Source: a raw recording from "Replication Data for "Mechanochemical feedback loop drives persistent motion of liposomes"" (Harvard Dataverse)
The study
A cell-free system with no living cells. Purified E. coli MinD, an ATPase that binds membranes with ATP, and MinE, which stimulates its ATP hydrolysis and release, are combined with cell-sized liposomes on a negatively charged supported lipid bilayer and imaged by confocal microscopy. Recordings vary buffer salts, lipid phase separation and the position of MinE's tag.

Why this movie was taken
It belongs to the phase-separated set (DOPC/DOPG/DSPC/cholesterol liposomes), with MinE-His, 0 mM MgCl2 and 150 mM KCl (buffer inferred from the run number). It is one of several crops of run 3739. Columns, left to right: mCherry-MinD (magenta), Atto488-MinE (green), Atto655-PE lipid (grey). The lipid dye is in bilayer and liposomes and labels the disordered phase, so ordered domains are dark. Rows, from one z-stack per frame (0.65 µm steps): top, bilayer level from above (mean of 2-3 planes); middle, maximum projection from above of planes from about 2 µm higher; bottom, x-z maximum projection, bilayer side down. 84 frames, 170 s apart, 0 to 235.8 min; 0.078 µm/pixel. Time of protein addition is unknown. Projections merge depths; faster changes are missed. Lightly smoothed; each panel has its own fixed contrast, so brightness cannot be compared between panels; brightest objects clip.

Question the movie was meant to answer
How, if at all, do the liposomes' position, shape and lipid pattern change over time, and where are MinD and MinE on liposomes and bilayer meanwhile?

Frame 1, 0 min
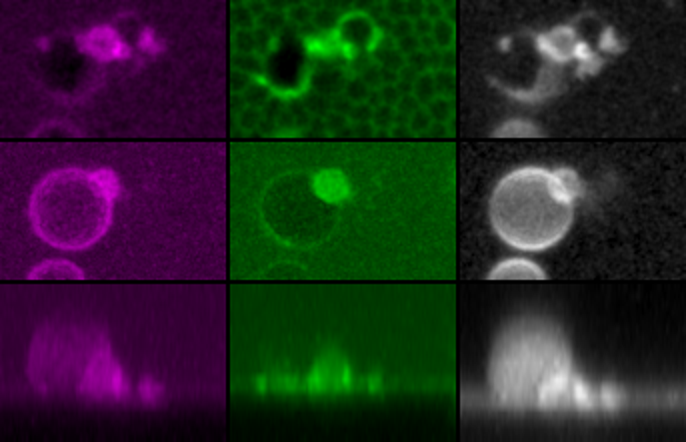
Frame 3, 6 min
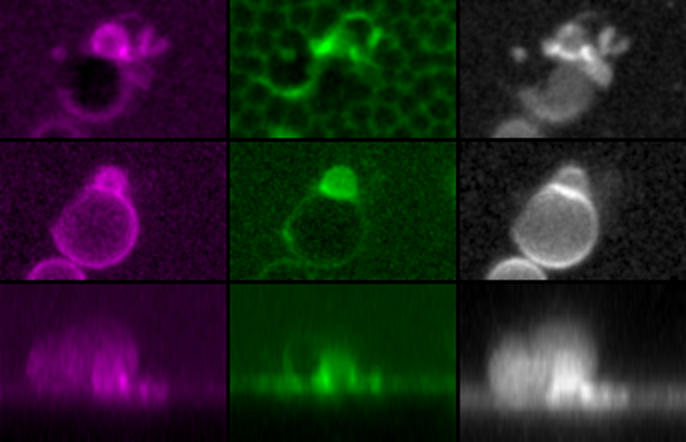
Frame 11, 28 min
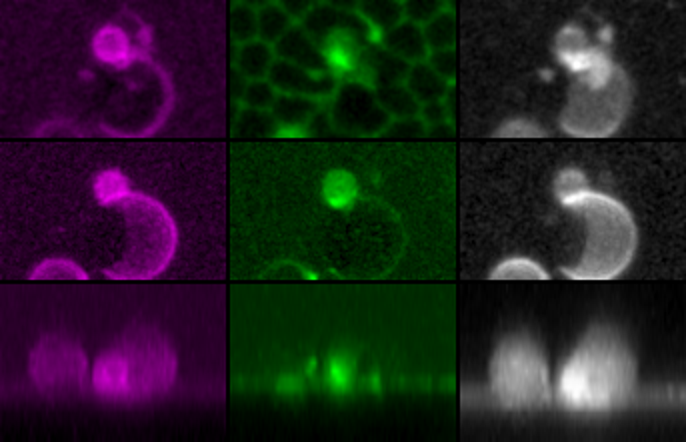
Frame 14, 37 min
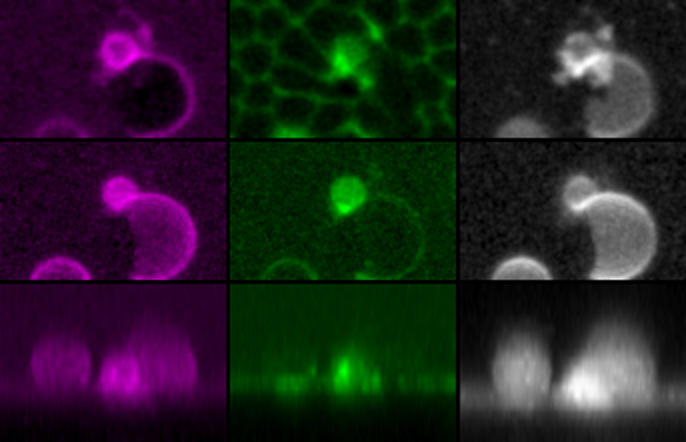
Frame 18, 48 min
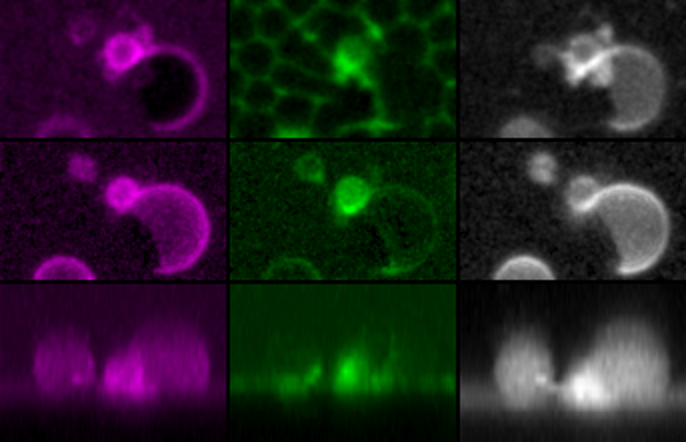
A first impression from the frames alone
The travelling liposome looks polarised: MinD-rich disordered wall in front, ordered domain and MinE line behind. Seen: during the main travel (about 28-57 min) a bright MinD arc outlines the leading half of the footprint, while the ordered, MinD-poor domain and later the MinE line lie on the trailing half. The MinD arc weakens toward 88-114 min, when travel has stopped and the domain has turned sideways and down. Inference: phase separation could give the vesicle a built-in front and rear by restricting MinD to one side, and travel could end when that asymmetry rotates out of the contact plane. The notes tested MinE as the drive but not MinD or the domain as the polarity axis. Alternative: the arc is only out-of-focus disordered wall, and the domain trails passively because the body rolls forward.

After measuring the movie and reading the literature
Most moving liposomes trail their ordered lipid patch
In four of five moving Min-protein liposomes measured, the vesicle travelled with its ordered, protein-poor lipid patch behind it, but whether the patch steers the vesicle or merely trails is untested, and in this movie the vesicle stopped about half an hour before the patch faded from view.

The test that would decide cause, the same motion without lipid domains, ATP or MinE, cannot be run here. The lag test, which could have supported steering, did not: the domain never usefully leads the heading.

What is seen is narrower. In four of five measurable liposomes the ordered domain lies behind the moving body. In the main movie this holds in 20 of 20 frames from 6 to 60 min (171 degrees, R 0.97), less well if the first two frames and slow frames are included (R 0.79). Fig-5, 3739-5 and 3739-3 give 171, 177 and 166 degrees. In 3739-3 the heading turned by about 150 degrees and the wall gap followed, although a second measure weakens late. The fifth, 3739-6, moved early with the gap only about 100-125 degrees from its heading, and counts against.

MinD is a weaker part of the story. The bright arc is mostly what a protein confined to the disordered phase would give, and its fading matches that wall leaving the base plane, since the MinD wall higher up is unchanged. MinD relative to lipid is lower in front than on the flanks throughout travel in Fig-5, but it was higher in front in the main movie until frame 13, so an early MinD front is not excluded. MinE is not rear-biased when the main vesicle first moves (0.59-0.98 to frame 13), only later (4.8 at frame 21).

The idea that travel ends when the asymmetry rotates away fails here: the vesicle has nearly stopped by 65 min, while domain contrast and arc persist to about 94 min. The vesicle also swings about an attached small vesicle, the domain turning with the orbit, and it reaches the crop edge; contact or an unseen obstacle may stop it. In Fig-5 and 3739-5, speed and domain contrast fall together.

Could the processing make this? Projection merges depths, so the arc, its fading and 'contrast' depend on tilt; ratios depend on fixed contrast and assumed gamma. Cropping hides neighbours, and the authors chose these crops, perhaps for clear cases. None of this readily makes the domain sit opposite the velocity in bodies heading different ways, but the sample may favour it.

I put 50% on phase asymmetry setting or stabilising heading and 35% on passive trailing. The source paper is about this motion but was not opened; that it reports this is inferred from file names. The nearest opened paper, PMC7986748, shows MinDE-driven spreading by adhesion; rear placement of a domain is what remains beyond it.

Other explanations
1. Passive trailing, with motion driven otherwise (adhesion, MinE gradient): about 35%. For: no lead of domain over heading; main vesicle jumps or rolls at frames 10-11. Against: free rolling should carry the domain round, yet in Fig-5 it stayed behind for about 10 um, nearly three radii. A sliding body would not have this problem, so this does not exclude passive trailing.
2. Swing around the attached satellite (main movie): supported as a local contribution. Frames 3-36: satellite-to-body direction sweeps 106 to 17 deg (11 at the lowest) and the domain turns with it (difference 84-123 deg). It may explain the domain turning and the stop. Against a rigid pivot: separation grows 2.9 to 4.3 um and the satellite moves. Satellite tracking jumps after frame 30. Fig-5 has no such attached vesicle.
3. The arc is only the disordered wall seen at the base plane: about 75% as the account of the arc and its fading; it does not explain the domain's rear position. Early main-movie MinD/lipid is against it.
4. Drift, crop, projection: drift is rejected (different headings within run 3739; neighbour centroid 61.6-65.1 px, frames 25-79). An obstacle beyond the crop edge, which the vesicle reaches, is not excluded.
5. MinE at the domain edge drives and MinD is secondary: not separable here; early motion without MinE rear bias is against it.

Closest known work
Nearest opened paper: PMC7986748 (passages read). MinDE oscillations drive spreading of flat vesicles on a supported bilayer through adhesion, and MinE accumulates at the rear of MinD zones. Same: MinDE work coupled to membrane adhesion, similar salt dependence. Differs: no travelling body with a lipid domain in the passages read. Left as new relative to it: the rear position of the domain in 4 of 5 liposomes, probably already in the source paper.
Source paper: no PMC id found, not opened (record only).
PMC12931262 (passages read): Janus phase-separated vesicles with a magnetic particle; domain boundaries deflect the particle. External drive, no Min proteins.
PMC9942188 (opening only): front-rear polarity in vesicles with actin.
PMC11811682 (opening only): placing lipid domains to polarise vesicles; no motion seen in the opening.

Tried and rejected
- Null by shifting the domain-angle series: observed 0.96, 0.85, 0.96, 0.98 (main, 3739-3, 3739-5, Fig-5) against shifted maxima 0.83, 0.89, 0.90, 0.98. It fails in 3739-3 and is uninformative in Fig-5, because headings and domains change slowly; support is across bodies, not within movies.
- 3739-3 by a second measure (interior brightness): 136-178 deg at frames 11-56, but 100, 110, 78, 57 and about 30 deg later; this late weakening goes against the wall-gap result. Fits there are rough.
- First fits of 3739-3 and 3739-6 were poor (timer text) and were redone on colour differences.
- Footprint lipid contrast as predictor of speed: 0.37, 0.38, -0.17.
- One script failed on panel size and was rerun. First Fig-5 frames are misfitted and left out.
- Travel windows were chosen after seeing the motion; 3739-5 and Fig-5 angles lose order after stopping.

